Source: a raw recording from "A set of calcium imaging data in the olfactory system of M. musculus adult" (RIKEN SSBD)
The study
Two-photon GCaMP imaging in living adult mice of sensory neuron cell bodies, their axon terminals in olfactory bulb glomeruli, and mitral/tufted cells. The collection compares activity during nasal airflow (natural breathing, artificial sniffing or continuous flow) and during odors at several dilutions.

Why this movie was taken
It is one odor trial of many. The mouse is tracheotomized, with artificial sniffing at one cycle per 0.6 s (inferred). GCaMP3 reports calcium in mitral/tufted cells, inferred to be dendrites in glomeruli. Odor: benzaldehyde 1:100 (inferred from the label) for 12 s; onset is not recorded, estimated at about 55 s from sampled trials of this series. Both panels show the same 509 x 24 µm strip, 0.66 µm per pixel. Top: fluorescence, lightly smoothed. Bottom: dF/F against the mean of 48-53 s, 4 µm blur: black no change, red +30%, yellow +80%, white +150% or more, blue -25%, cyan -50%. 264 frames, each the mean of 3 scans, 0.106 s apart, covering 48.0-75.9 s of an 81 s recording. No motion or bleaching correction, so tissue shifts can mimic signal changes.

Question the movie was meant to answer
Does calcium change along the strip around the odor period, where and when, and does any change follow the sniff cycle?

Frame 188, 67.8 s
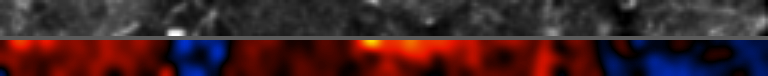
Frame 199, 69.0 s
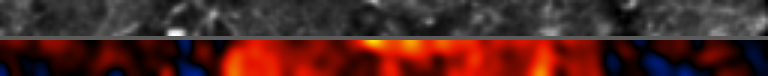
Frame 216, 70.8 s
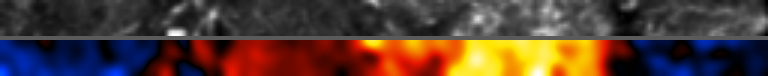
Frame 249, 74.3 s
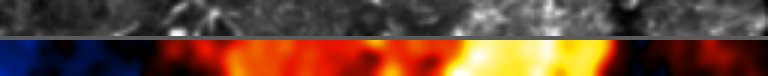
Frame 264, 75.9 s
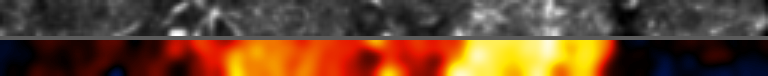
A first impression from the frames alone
The late plateau ripples nearly opposite in sniff phase to the odor response. Seen: during odor the leading territory and far end peak almost together. From 69.6 s the leading territory peaks about 0.2-0.25 s later in the cycle, while the far end returns to its pre-odor timing; the notes report this in all four trials. Inference: a clean sniff may briefly suppress self-sustained activity through feedforward inhibition, so the same glomerulus would change from being excited by sniffs to being interrupted by them. Caveat: a swing of about 10 points either side on a signal near 205% of baseline is only about 5% of actual fluorescence, so a depth movement acting on brightly lit processes is a more serious rival than the dF/F size suggests.

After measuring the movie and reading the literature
Sniff rhythm nearly reverses after a strong odor
In one strip of a living mouse's olfactory bulb, the most odor-driven territory and its neighbor peak with each sniff during odor, but in all four repeats their sniff rhythm is shifted by about a third to nearly a half of a cycle in the seconds after the odor ends, for a cause that remains untested.

The cause is untested: no movie here stops sniffs, shows airflow, images the sensory terminals or carries a reference dye. What follows is firm on timing and open on mechanism.

Benzaldehyde drives one territory of mitral/tufted dendrites strongly, with a peak at every 0.6 s sniff. After the odor it falls nearly to rest, then climbs to about three times baseline. The first reader saw the late ripple running nearly opposite to the odor ripple. It does. Relative to a common clock it peaks 255-264 ms later than in odor, 153-158 degrees of a cycle, in four of four movies. It is in phase with a weakly responding zone in 64 of 64 odor cycles and 0 of 40 late cycles. The period is unchanged.

Three corrections narrow the claim. The reversal starts at about 68.4 s, before the plateau. It is not exclusive to the lead: the neighboring mid zone also turns late, in phase in only 4 of 40 late cycles. And the far right is not the opposite pole: its weak clean-air ripple is itself late, close to the lead's. Near-antiphase holds against far left and the lead's own odor response; against the clock zone it is 124-139 degrees.

Motion is unlikely but not excluded. Lead pixels all move with the same sign and similar fraction, in-plane motion is near noise there, and a 60 nm shift would change the lead by at most 0.13%. The dark gap beside it has 0.1-1.7% ripple. Yet the clock zone ripples 6-10% with little odor response, so some tissue motion probably exists, and depth was not measured. Averaging three scans, dF/F scaling and gamma do not produce the phase change.

Interruption by each clean sniff remains one option. Troughs fall near far left's clean-air peak, and falls are slower than passive decay. But several results weigh against it: the equally elevated second territory is not interrupted; the ripple precedes the plateau and shrinks as a share of it; the late phase drifts earlier by 24-49 ms; and PMC8059884 found little evidence for feedforward suppression of these cells. Odor desorbing between sniffs, or late excitation in each cycle, fits about as well.

Clean-air suppression is known in single mitral/tufted cells (PMC6597857). What is left as new is its possible appearance after odor in territories that odor sniffs had excited. The searches found no such report, but the probable source paper could not be opened, and all four trials share one field and odor. Skipping single sniffs after odor, with terminal imaging and a reference dye, would decide.

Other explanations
1) Residual odor plus recovering sensory neurons (about 25%): odor desorbing between sniffs, flushed by clean air. Fits onset about 1 s after odor and the high dose. Untested. Against: one would expect a fading signal rather than one that rises to 74 s, unless recovery from strong adaptation dominates (inference).
2) Late-phase excitation each cycle, from late airflow-driven input or intrinsic bursting (about 23%). For: far right already has a late clean-air ripple without a plateau, mid also turns late, and the rise builds in steps. Untested.
3) Depth motion of lit processes (about 8%). Against: all native lead pixels share sign, median 7.3-8.2% and IQR about 6.5-9%; lead in-plane motion late is 3-6 nm in x and 6-10 nm in y, near noise; a 60 nm in-plane shift would change the lead by at most 0.13%; the dark gap beside the lead has 0.1-1.7%, and the second zone little, ripple. For: the weakly responding clock zone itself ripples 6-10%, and the fit there gives 16-66 nm of sniff-linked y motion, so some tissue motion probably exists; a motion term hidden under the odor response is not excluded by constant phase alone.
4) Scattered light from the lead into mid or far right (concerns extent only): unlikely, since the dark gap shows no consistent late ripple (23 of 40 cycles in phase, 0.1-1.7%).
5) Indicator kinetics (under 3%): a first-order filter lags at most 90 degrees (inference).
6) Sniff clock shift, duplicate movies or splice (under 2%): same period, unmoved clock, different sniff phase at start in each movie.

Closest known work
Nearest, PMC6597857 (passages opened): artificial inhalation with GCaMP6f; phasic suppression locked to clean-air inhalation in 21 of 231 superficial tufted and 2 of 89 mitral cells, detectability depending on ongoing activity; notes incomplete odor clearance after stimuli. Same: the kind of event proposed, and a rival. Left as new: the same glomerular territory moving from sniff-peaked in odor to near antiphase about 1 s after odor, in 4 of 4 repeats.
PMC7378796 (passages opened): sniff-locked phases of mitral and tufted cells, hyperpolarization after inhalation in putative tufted cells; no post-odor reversal in passages seen.
PMC8059884 (abstract and passages opened): calcium suppression nearly always accompanied by reduced glutamate signal; against feedforward inhibition.
PMC8578712 (passages opened): pharmacology of glutamatergic drive; not post-odor phase.
PMC6397952 (passages opened): responses selective for falling concentration; not a phase reversal.
PMC3610170 (passages opened): offset responses follow sniff bursts in awake mice; here the rhythm is regular.
PMC4672005 (opened): adaptation; the passages shown were methods only.
PMC5179112 (abstract only): breathing-locked excitation then inhibition without odor.

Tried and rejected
My earlier draft said that the lead ALONE reverses; a check rejects this (mid is in phase in 4 of 40 late cycles). Rejected too: onset with the plateau at 69.6 s (it begins about 68.4 s), and far right as the antiphase reference.
Raw-data handling: 3-scan means at 0.106 s give about 5.7 samples per sniff, so the 1.67 Hz rhythm is well below the sampling limit; fixed-phase locking in four movies makes aliasing unlikely, though sub-frame waveform is lost. dF/F scaling is not the cause: raw gray without gamma inversion gives 208-214 ms late against the clock zone. No lead pixels saturate late; at most 4% in single odor frames. Low-end clipping of dark pixels affects percentages, not phase (inference). The excerpt (48-75.9 of 81 s) hides how the plateau ends. The 24 um strip, one plane, cannot measure depth motion. The lead's pre-odor ripple is too weak (1.0-3.2%) for a firm rest phase.

